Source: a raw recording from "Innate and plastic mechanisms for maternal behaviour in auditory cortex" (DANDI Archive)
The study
Mouse pups away from the nest emit ultrasonic distress calls, and virgin females can learn to retrieve them while co-housed with a mother and litter. The authors image calcium in auditory cortex of female mice during tones, pup calls and calls morphed to be faster or slower, to ask how much of the sensitivity to calls is innate and how experience and oxytocin shape it.

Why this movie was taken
It is one of many unedited recordings in the collection. This virgin was imaged 24 h after her first retrieval; earlier, during co-housing, slowed calls were played while her oxytocin neurons were inhibited with halorhodopsin. Tempo-morphed calls (changed interval between syllables) were played during this recording, but sound times are not stored. In vivo two-photon imaging, one grey panel; neurons express synapsin-driven GCaMP6f (brighter when calcium rises with firing). The clip is 232 frames, 0.256 s apart (0 to 59.14 s), an excerpt from raw frames 201-434 of 820. It is a 3-frame running mean (0.8 s), so fast events are blurred, with slight spatial smoothing, fixed contrast and 1.5-fold enlargement. Motion and bleaching are not corrected. Scale is not recorded; the view may be rotated or mirrored. It was not chosen for its content and may be uneventful.

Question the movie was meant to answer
Do auditory cortex neurons in this female change in calcium signal while tempo-morphed pup calls are played, and if so which cells and when?

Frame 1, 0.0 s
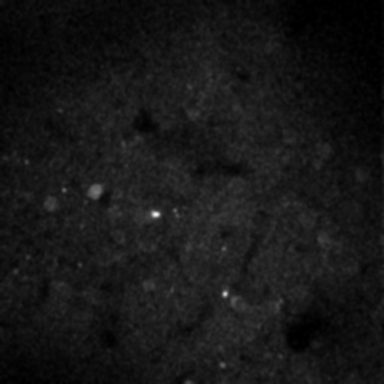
Auditory cortex of a virgin female, a day after her first pup retrieval, is at low calcium across most of this plane. The neurons express GCaMP6f, which brightens when spikes open voltage-gated calcium channels and fades over some hundreds of milliseconds as calcium is buffered and pumped out. Excitatory cells here receive thalamic and cortical input shaped by local inhibition, and other work suggests that oxytocin, by weakening that inhibition, helps tune them to pup calls. The test is whether changing the interval between syllables changes which cells respond.

Few somata stand out from the dim neuropil, the mesh of axons and dendrites. One resting neuron shows the usual ring, since GCaMP is mostly kept out of the nucleus. A rounder soma glows throughout; its nucleus has probably filled with indicator, as happens in strongly expressing cells, although high calcium is possible. The two brightest spots are much smaller than somata, so they may be neurites cut in cross-section, or autofluorescent granules such as lipofuscin; only changes over time can help tell these apart. Dark unlabelled gaps are probably blood vessels. One frame gives no baseline, so no cell can yet be called responsive.

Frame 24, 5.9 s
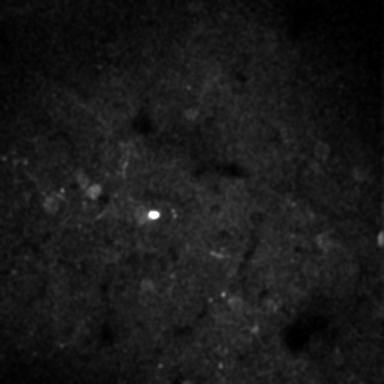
The tissue is probably moving through the focal plane, and this accounts for most of the change better than firing does. At about 1 s a round soma appears beside the brightest spot; it is gone by 1.8 s and partly back near 3 s, each time for three averaged frames, as one displaced raw frame would last. A GCaMP6f transient could rise that fast but would leave a tail, and while the soma is visible the neighbouring spot dims, the ring-shaped neuron near the second spot fades and a vessel gap changes shape. Breathing or body movement is a likely cause.

The second bright spot may be an exception: it brightens by about two thirds from 0 to 0.8 s while the landmarks hold still, then dims to under half of that peak by 5 s. Calcium in a cut neurite could do this, though so small a structure is easily lost by slow drift. From about 4 s, thin neurite segments and a dim soma beside the round, filled neuron come into view, while the brightest spot enlarges and saturates. Slow axial drift would do this; rising calcium in the spot's process is possible. The round neuron stays nearly steady apart from the jerks. No call response can be assigned yet.

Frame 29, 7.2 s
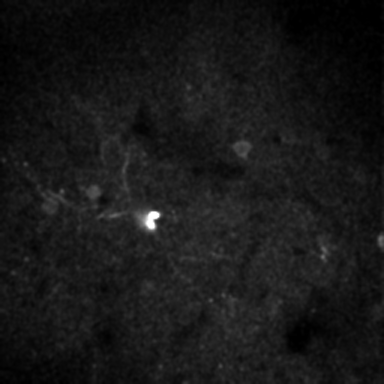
The tissue drifts slowly in depth until 6.9 s, then probably jumps to another plane by 7.2 s, so this step is weak evidence for a calcium response. A ring-shaped neuron appears beside the elongated vessel gap as the round, filled neuron dims, somata near the second bright spot fade and a thin vessel gap loses contrast. Firing could brighten the new neuron, but would not change the vessel or dim the others at the same time.

In the same step, the brightest spot gains a second saturated lobe, and longer stretches of neurite appear, pointing toward it from two sides. Because the round neuron is not doubled, the lobe is probably another part of the structure at the new depth rather than a sideways-shifted copy. This makes a single small granule less likely; the neurites may belong to a strongly filled cell, but their connection is not resolved, and a cluster of autofluorescent granules remains possible.

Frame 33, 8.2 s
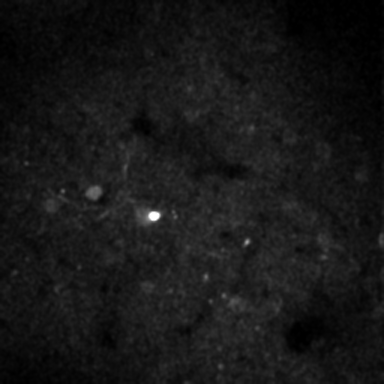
The cortex most likely moves back toward its earlier depth, so the neurons cannot be said to have fallen silent or begun firing. The displaced view stays unchanged for three averaged frames, to 7.7 s, as one displaced raw frame would. By 7.9 s the ring-shaped neuron is lost, the elongated vessel gap beside it darkens, the round, filled neuron brightens and the neurites shorten to fragments. Ending a GCaMP6f transient could dim the ring neuron, but it would not sharpen a vessel or brighten another cell in the same step. This strengthens the earlier reading of a jump in depth, probably a very brief body movement.

The brightest structure loses its second lobe at the same moment while the first stays saturated, which fits a lobe lying at a different depth. Two small spots farther into the neuropil brighten from 7.9 to 8.2 s. They may be neurites or boutons taking up calcium, but continued settling of the tissue is equally plausible. No call response can be assigned.

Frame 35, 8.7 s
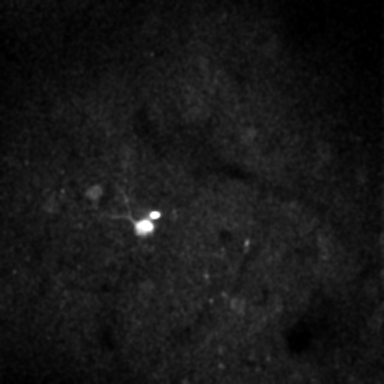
The cortex has most likely jumped in depth again, bringing a very bright cell body into the plane. Nothing changes until 8.4 s. By 8.7 s a saturated body, a little wider than the round, filled neuron, sits beside the brightest spot, with a process that leaves it and forks in two. A GCaMP6f transient could rise this fast, but it would not also dim the round neuron and reshape the elongated vessel gap. The body lies where the round soma appeared at 1.0 to 1.5 s, so this is probably the same cell, exposed more fully.

The forked process makes this probably a strongly filled neuron with a branching dendrite, and the dim glow beside the spot at 8.2 s was perhaps its out-of-focus light. An autofluorescent, granule-laden microglial cell remains possible. The second lobe at 7.2 s may have been part of this body. The smaller spot stays saturated in place, so whether it belongs to the same cell is unresolved. Because the body is saturated, its calcium cannot be judged, and no call response can be assigned.

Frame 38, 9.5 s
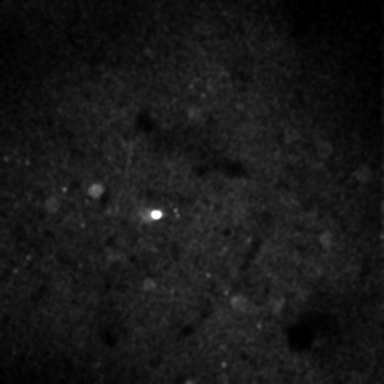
The cortex most likely returns from a very brief jump in depth, carrying the bright cell body and its forked process out of the plane rather than that cell falling silent. The body looks steady from 8.7 to 9.2 s and is gone at 9.5 s. Because each frame averages three, this fits one raw frame, about 0.26 s, like the displaced view at 7.2 to 7.7 s. A GCaMP6f transient would leave a fading tail, and would not sharpen the round, filled neuron in the same step.

The faint glow beside the smaller saturated spot fits the body's out-of-focus light. Averaging can merge different depths, so their closeness does not show that they are connected. Meanwhile the second bright spot fades, two small puncta sharpen and other somata emerge, probably through slower drift. No call response can be assigned.

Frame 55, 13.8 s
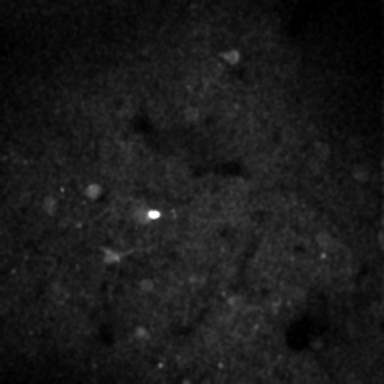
At least one neuron has probably fired in two bouts: this is the first change in these cells that calcium explains clearly better than movement. A cell below the brightest spot, barely visible at 9.5 s, brightens with its branching dendrites by 10.2 to 10.5 s, fades by 11.0 s, then rises to a peak twice as strong near 12.5 s and declines through 13.8 s. The round neuron, the paired puncta and the vessel gaps look much the same at these times, so a depth change is unlikely to pick out this cell. Spikes travelling back into dendrites would fill soma and branches together, and the gradual fall fits GCaMP6f decay after a burst. A brief jerk at 11.3 to 11.8 s, which blurs the vessels and distorts the bright spot, comes just before the larger rise; arousal linked to the movement may have helped to drive it.

From 13.3 s a distant ring-shaped neuron beyond the elongated vessel gap and a soma well below the branching neuron brighten together, both strongest at 13.8 s. Both are almost invisible at 10 to 12.5 s in a very similar plane, so both are probably firing, though each needs its decay followed. Without sound times, none can be called a call response.

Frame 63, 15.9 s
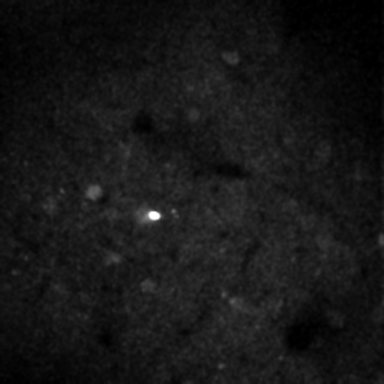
Several neurons are probably returning to low calcium together, each over about a second or more, while one of them fires again. The branching neuron dims steadily, from about two thirds of its peak at 13.8 s to under half by 15.1 s, and the branches are lost before the thicker soma. The soma well below it decays smoothly and is almost gone by 15.4 s. The round neuron and vessel gaps change little meanwhile, so clearance of calcium explains these falls better than a slip in depth, although small shifts may exaggerate the loss of thin branches.

The distant ring-shaped neuron drops to about half its peak by 14.8 s, then brightens again to three quarters of it at 15.4 to 15.6 s before falling at 15.9 s. A second rise during steady focus is what further spikes would add, which supports the reading that it fired at 13.8 s. A soma on the far side of the large vessel gap also brightens from 14.3 s, peaks at 15.1 s and has halved by 15.9 s, probably its own transient. Which sounds, if any, accompanied these cannot be known here.

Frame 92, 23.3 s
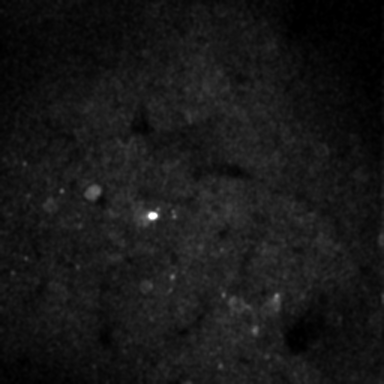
The neurons show a few weak calcium signals over these seven seconds, among repeated small jerks. The ring-shaped neuron on the far side of the round, filled one about doubles in brightness at 16.6 to 16.9 s and declines through 18.4 s; a jerk at 16.9 to 17.4 s overlaps it, but the tail outlasts the jerk, so a small transient is probable. The distant ring-shaped neuron is gone by 17.2 s and the soma beyond the large vessel fades slowly until about 19.5 s, as decaying calcium would. The branching neuron stays faint, without dendrites, so it has probably returned to low calcium.

A pair of puncta past the end of the elongated vessel gap appears at 17.9 s, peaks at 18.4 s and shrinks to one spot that lasts beyond 20 s; boutons or a neurite taking up calcium could do this, but so could drift. At 20.2 to 20.7 s and again at 21.2 to 21.8 s the brightest structure is two-lobed for three averaged frames, as a single displaced raw frame would make it.

From 22.3 s a soma on the near side of the large vessel gap and its pointed edge brighten, while the round neuron stays nearly steady. It may be firing, but new puncta sharpen elsewhere, so its decay must be followed.

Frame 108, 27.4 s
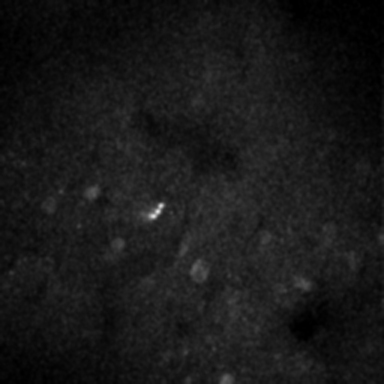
At least two neurons probably fire briefly while the cortex holds nearly steady, before the tissue jerks again. The soma beside the large vessel gap and its pointed edge stay bright from 23.3 to 23.8 s, then dim by 25.3 s. A distant cell near the edge of the field appears by 24.1 s, is brightest at 24.6 s and has fallen below half by 25.3 s, with a faint tail beyond 26 s. The round neuron and vessel gaps barely change meanwhile, so rise and decay of GCaMP6f calcium explains these cells better than depth, although small local shifts remain possible.

By 27.4 s the vessel gaps blur, the round neuron dims and a ring-shaped neuron and other somata emerge, so these cells have probably moved into the plane. The brightest structure becomes three dimmer beads, most likely one spot averaged at three positions, though a beaded neurite is possible. Without sound times, neither probable transient can be called a call response.

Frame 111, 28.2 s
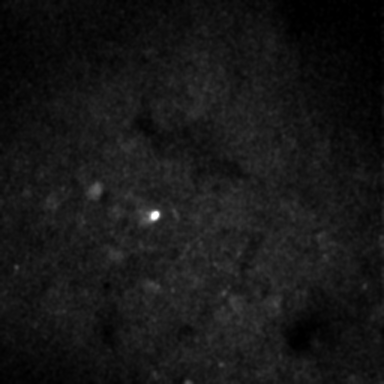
The cortex most likely settles after a jerk, carrying the briefly exposed neurons back out of the plane; their loss says nothing about their firing. The ring-shaped neuron holds to 27.6 s, dims by 27.9 s and is gone at 28.2 s, together with the elongated cell beside it and the soma by the large vessel gap. A decaying GCaMP6f transient could dim one cell, but here several fade together while the thin vessel gap sharpens and a short neurite and small puncta come into focus.

The brightest structure goes from three beads to an unequal pair at 27.9 s, then to one saturated spot. That is how a single spot would look as displaced frames leave the three-frame average, so a beaded neurite is now unlikely. Some earlier two-lobed appearances may have the same cause. The round neuron stays visible and regains its shape, giving no sign of a new transient. No call response can be assigned.

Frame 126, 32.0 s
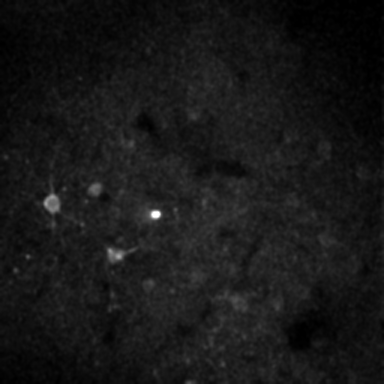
Two neurons have probably just fired at nearly the same time, the strongest evidence for calcium activity since the burst near 12 s. The branching neuron below the brightest spot and a ring-shaped neuron on the far side of the round, filled one are only faint patches from 28.7 to 30.2 s. Both are bright by 32.0 s, with their processes filled. The round neuron, the elongated vessel gap and the small puncta beside the brightest spot look much as they did at 30.2 s, so the plane is similar and depth alone is unlikely to pick out these two cells. Spikes invading the dendrites would load soma and branches together.

Their onset falls after 31.2 s, as the tissue settles from a jerk that splits the brightest spot into beads and dims the round neuron. Shared auditory input could drive both cells, but so could arousal linked to movement. Their decay must be followed, and without sound times neither can be called a call response.

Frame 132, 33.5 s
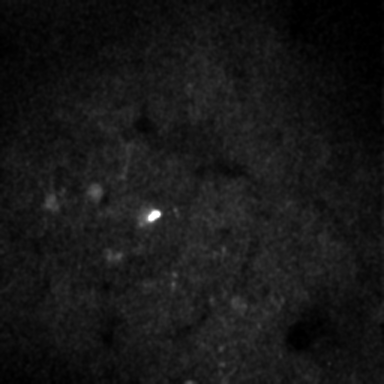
The two neurons are probably clearing calcium together after their near-simultaneous firing, though the end of the decay is hidden by another shift in depth. The branching neuron and the ring-shaped neuron stay bright with filled processes until about 32.5 s, then both dim gradually through 33.0 s while the round neuron keeps its brightness and shape. That parallel fall, over a fraction of a second, fits calcium being buffered and pumped out and supports my reading of firing. Some slow drift is already under way, however: a faint ring-shaped cell near the large vessel gap comes and goes, and small puncta sharpen.

From 33.3 s both cells drop faster and lose their dendrites just as the round neuron blurs, the elongated vessel gap fades, a thin neurite emerges and the brightest spot gains a second lobe. Tissue movement therefore probably exaggerates this last step. The shared timing could reflect common input or arousal; no call response can be assigned.

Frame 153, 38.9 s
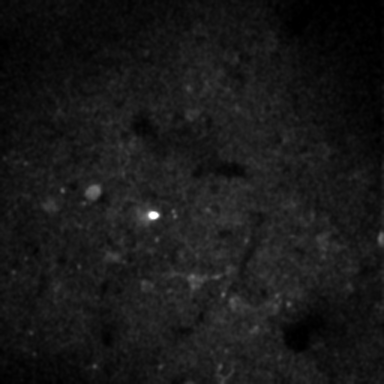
A neuron between the brightest spot and the large vessel gap has probably just fired. Nothing marks its place at 37.9 s, but its thin processes appear by 38.4 s and its soma is bright by 38.9 s, as expected if spikes carry calcium into the dendrites. The elongated vessel gap and the paired puncta barely change. The round, filled neuron rises by about a third from 37.9 to 38.7 s and partly falls by 38.9 s, more than it does in matching planes, so it may have taken up a little calcium too.

At 34.0 to 34.3 s, when the plane recovers, the earlier near-synchronous pair is again brighter than at 33.8 s, then fades over the next second. Calcium left from their burst explains this, and it confirms that the sudden loss at 33.5 s was partly movement. The distant cell near the field edge that brightened at 24.6 s rises again from 34.6 s and stays above its resting level to 36.6 s, probably a second, weaker transient.

A punctum below the brightest spot peaks near 37.9 s and fades by 38.9 s; this may be a brief bouton or neurite transient, or drift. At 35.3 s a jerk brings back the bright body and its process on the same side as before, supporting a fixed cell at a neighbouring depth. No call response can be assigned.

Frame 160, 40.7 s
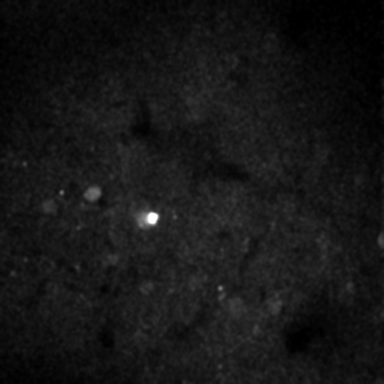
The neuron between the brightest spot and the large vessel gap is probably clearing calcium after firing, but a shift in depth hides part of its decay. Its soma and processes stay bright to 39.2 s and weaken slightly by 39.4 s, in a nearly steady plane. By 39.9 s the processes are lost and the soma is a blurred patch, just as the thin vessel gap and paired puncta lose contrast. The patch then fades through 40.5 s, while the two ring-shaped somata near the large vessel stay visible, so calcium decay probably contributes.

The distant ring-shaped neuron that fired at 13.8 and 15.6 s lights up again in the same place, far beyond the elongated vessel gap. It is clear by 39.2 s, brightest at 39.7 s and nearly gone by 40.7 s, while the round neuron stays steady and planes of similar appearance elsewhere do not show it. This is probably another transient in the same cell. The soma below the branching neuron, which brightened with it at 13.8 s, reaches only about half its earlier level, so the two are not equally active each time.

By 40.7 s the brightest spot broadens, glow grows beside it and the ring-shaped somata blur, so the tissue is probably moving toward the bright body's depth. No call response can be assigned.

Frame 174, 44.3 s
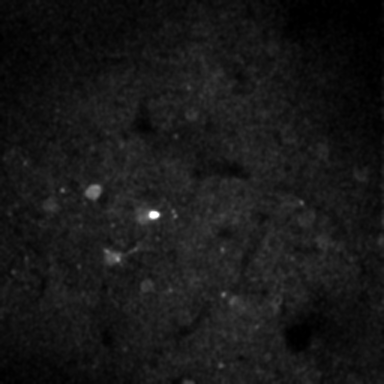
The branching neuron below the brightest spot has probably fired again, its third bright episode after those at 10 to 14 s and 32 s, and the round, filled neuron has probably begun to fire too. The branching neuron is barely visible at 42.5 s, but by 43.0 s its soma and a thin process emerge while the round neuron, the paired puncta and the vessel gaps hardly change, so calcium explains this onset better than depth. Its soma remains visible at 43.8 s despite a shift in depth that dims the round neuron and hides the process. By 44.3 s soma and process are much brighter still, probably from further spikes, with some help from refocusing.

The round neuron regains its usual brightness at 44.0 s as focus returns, but by 44.3 s it is about 40% brighter than that, more than in any earlier plane that looks like this one. Calcium is therefore the likelier cause, though its decay must be followed. The ring-shaped cell beyond it, the branching neuron's probable partner at 32 s, stays faint this time, so the two are not always active together.

At 41.2 s the bright body returns on its usual side and retreats by 41.7 s, again fitting a fixed cell exposed by movement. No call response can be assigned.

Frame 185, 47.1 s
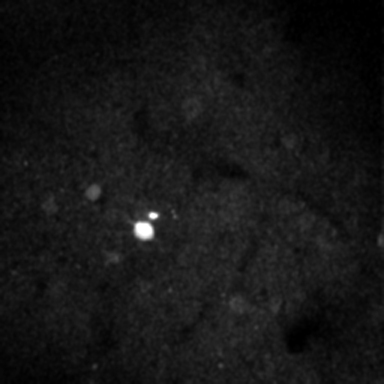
The round, filled neuron has probably just shown the longest transient so far, while the branching neuron clears calcium from its third burst. The round neuron peaks at 44.5 s, about two thirds above its usual brightness, stays near that to 45.8 s and then declines to about a third above it by 46.8 s. The vessel gaps and paired puncta match earlier planes in which it was much dimmer, and its outline stays the same, so firing explains this better than focus. A nucleus apparently filled with indicator has therefore not made it unresponsive.

The branching neuron's soma and process are brightest at 44.3 to 44.5 s and fade through 45.6 s, the process going first. A shift at 45.8 to 46.3 s blurs the vessel gaps and dims the soma further; by 46.8 s it has recovered to about its level at 45.6 s, still above rest. Part of the dip was therefore movement, but the fall before it came in a steady plane and fits GCaMP6f decay.

At 47.1 s the bright, filled body and a short process suddenly appear, most likely through another jerk in depth: the round neuron and several somata weaken in the same step. The body is not centred on the earlier glow, so reading that glow as its out-of-focus light is less secure, although a sideways jerk could offset it. No call response can be assigned.

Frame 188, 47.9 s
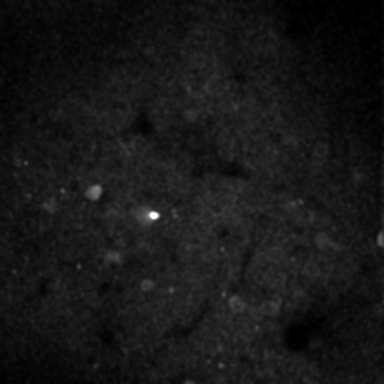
The cortex has most likely returned from another single-frame jerk, taking the bright, filled cell body with it, so its loss says nothing about its firing. The body and its short process hold one place and brightness from 47.1 to 47.6 s and vanish together at 47.9 s: three frames, as one raw frame would last in this average. A GCaMP6f transient would leave a fading tail. Because the body saturates even when averaged with frames that probably lack it, it must be very bright, which fits a neuron overfilled with indicator, nucleus included. In mouse somatosensory cortex, nucleus-filled cells had abnormal spontaneous calcium activity [PMC9699699], so it might be a poor reporter of calls.

The round neuron and paired puncta regain contrast in the same step. The round neuron comes back about a fifth brighter than its usual level but dimmer than before the jerk, so its calcium is probably still clearing after 44.5 s. The ring-shaped neuron beyond the elongated vessel gap fades and a small round soma well below the brightest spot clears; refocusing explains these better than firing. The glow beside that spot persists, probably out-of-focus light from a neighbouring depth. No call response can be assigned.

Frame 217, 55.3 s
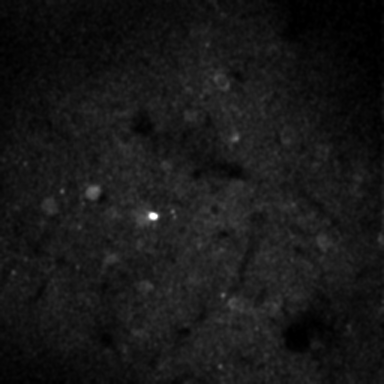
The auditory cortex neurons show no strong new burst for most of this interval; slow drift in depth probably changes which cells are sampled, until small calcium rises near its end. The round neuron, still slightly bright to 49.7 s, is back at its usual level by 52 to 55 s, completing a decay of several seconds. The field-edge soma stays bright to 51.7 s apart from the jerk and is lost by 52.7 s, while the ring-shaped somata near the large vessel soften and the neuron beyond the round one becomes clearer. Opposite, lasting changes like these fit drift better than firing.

By 54.0 s a faint ring-shaped neuron appears beyond the elongated vessel gap, nearer to it than the distant one that fired at 13.8 and 39.7 s, and it remains at 55.3 s. A compact bright spot emerges between it and that gap at 54.8 s. The soma well below the branching neuron, which brightened at 13.8 s, also glimmers at 54.0 to 54.8 s. The round neuron and paired puncta change little, so all three may be taking up calcium; but a small dark gap sharpens beside the ring neuron, so refocusing is possible until a decay is seen.

The branching neuron stays faint in both steadier stretches, so its third burst was not followed by another visible one. At 49.9 to 50.4 s a jerk elongates the brightest spot only briefly. No call response can be assigned.

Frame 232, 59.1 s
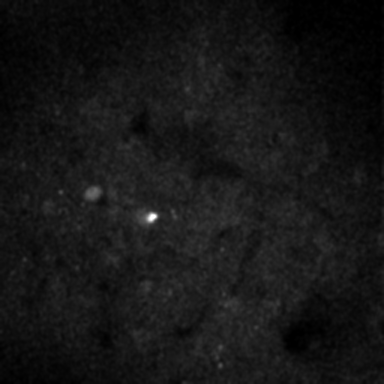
The soma well below the brightest spot, which also brightened at 13.8 s, has probably just fired strongly, giving the clearest single calcium transient of the movie. It is hardly distinguishable from the neuropil at 55.8 s, rises from 56.3 s to a peak at 57.1 s and falls to half by 57.9 s, leaving a faint patch at 58.4 s. The paired puncta, the vessel gaps and the faint soma nearer the brightest spot barely change meanwhile, and it is nearly invisible in the matching plane at 56 s, so depth would not pick out this cell. A fast rise and slower fall fit a short burst whose calcium is then cleared. The round, filled neuron brightens by about a third at 57.3 to 57.9 s and returns by 58.9 s, perhaps a small transient of its own.

The faint ring-shaped neuron and the compact spot beside it fade by 56.1 s, while the small dark gap next to the ring appears to remain. That favours calcium decay over refocusing.

By 59.1 s the brightest spot gains a lobe and the vessels and several somata blur, probably another jerk. The movie thus supports sparse, mostly unsynchronised firing, but without sound times it cannot tie any of it to the calls or their tempo.

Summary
Neurons in this virgin female's auditory cortex fire sparsely, most at low calcium at any one time, but several fire more than once. Spikes open voltage-gated calcium channels and GCaMP6f brightens; it dims as calcium is buffered and pumped out. A neuron with branching dendrites probably fires near 10 and 12 s, again near 32 s almost together with a ring-shaped neuron beyond the round, filled one, and at 43 to 44 s without that partner. The round, filled neuron shows the longest transient: about two thirds above its usual brightness at 44.5 s, decaying over several seconds. A distant ring-shaped neuron fires at 13.8 and 15.6 s and again near 39.7 s. A soma well below the brightest spot brightens at 13.8 s and, with the cleanest rise and decay, at 56.3 to 58.4 s. Other probable transients occur in a soma beyond the large vessel gap (15 s), one on its near side and a distant cell near the field edge (23 to 26 s), and a neuron between the brightest spot and that vessel (about 39 s). The tissue also drifts and jerks in depth, exposing a very bright cell body for about one raw frame at a time near 1, 9, 35.5, 41 and 47.4 s. Most steps that last exactly three averaged frames are movement rather than firing.

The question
The movie answers this only in part. Some neurons probably change their calcium signal during the recording: the branching neuron (10.2 to 15, 32 to 33 and 43 to 45.6 s), its partner (32 to 33 s), the round neuron (44.3 to 46.8 s), the distant ring-shaped neuron (13.6 to 16 and 39 to 40.5 s) and the soma well below the brightest spot (13.6 to 14.6 and 56.3 to 58.4 s) are the best cases, because each far exceeds its brightness in other frames that show a matching plane. Whether any change was evoked by calls, or depended on their tempo, is not answered at all: sound times are missing, spontaneous activity is expected, and depth shifts hide or mimic weaker transients. Similar transients also occur in this mouse in a recording made with pure tones, so their presence alone is not specific to calls. Nor can one recording show an effect of retrieval experience or oxytocin.

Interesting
1. Three of the strongest rises, in the branching neuron at 12 s, in that neuron and its partner at 32 s and in the round neuron at 44.3 s, begin within about a second after a jerk. In other work, brief body twitches accompany whisking and pupil dilation, can be triggered by tones, and modulate some auditory cortex neurons [PMC13326863]. Arousal or sound could therefore drive both movement and firing here. My confidence is low: jerks are frequent, other transients have none before them, and I noticed the pattern afterwards. Motion-corrected traces aligned to sound times, whisking and pupil size would test this.

2. The round neuron and the very bright body appear filled throughout, yet the round one still gives a clear transient. Nucleus-filled cells had abnormal calcium activity in somatosensory cortex [PMC9699699]; the slow decay here could reflect that, or simply prolonged firing. I am moderately sure of the filling, much less of its effect. Nuclear counterstaining and comparing evoked responses with ring-shaped neighbours would help.

3. Coactive cells change partners: the distant ring-shaped neuron and the soma below rise together at 13.3 s, but only the first is strong at 39.7 s and only the second at 57 s; the branching neuron is joined by the ring-shaped partner at 32 s and by the round neuron at 44 s. Shared input that varies from event to event, such as different sounds, would do this, but so would chance. My confidence is low with so few events. Repeated presentations of each call tempo would show whether the pairings recur.

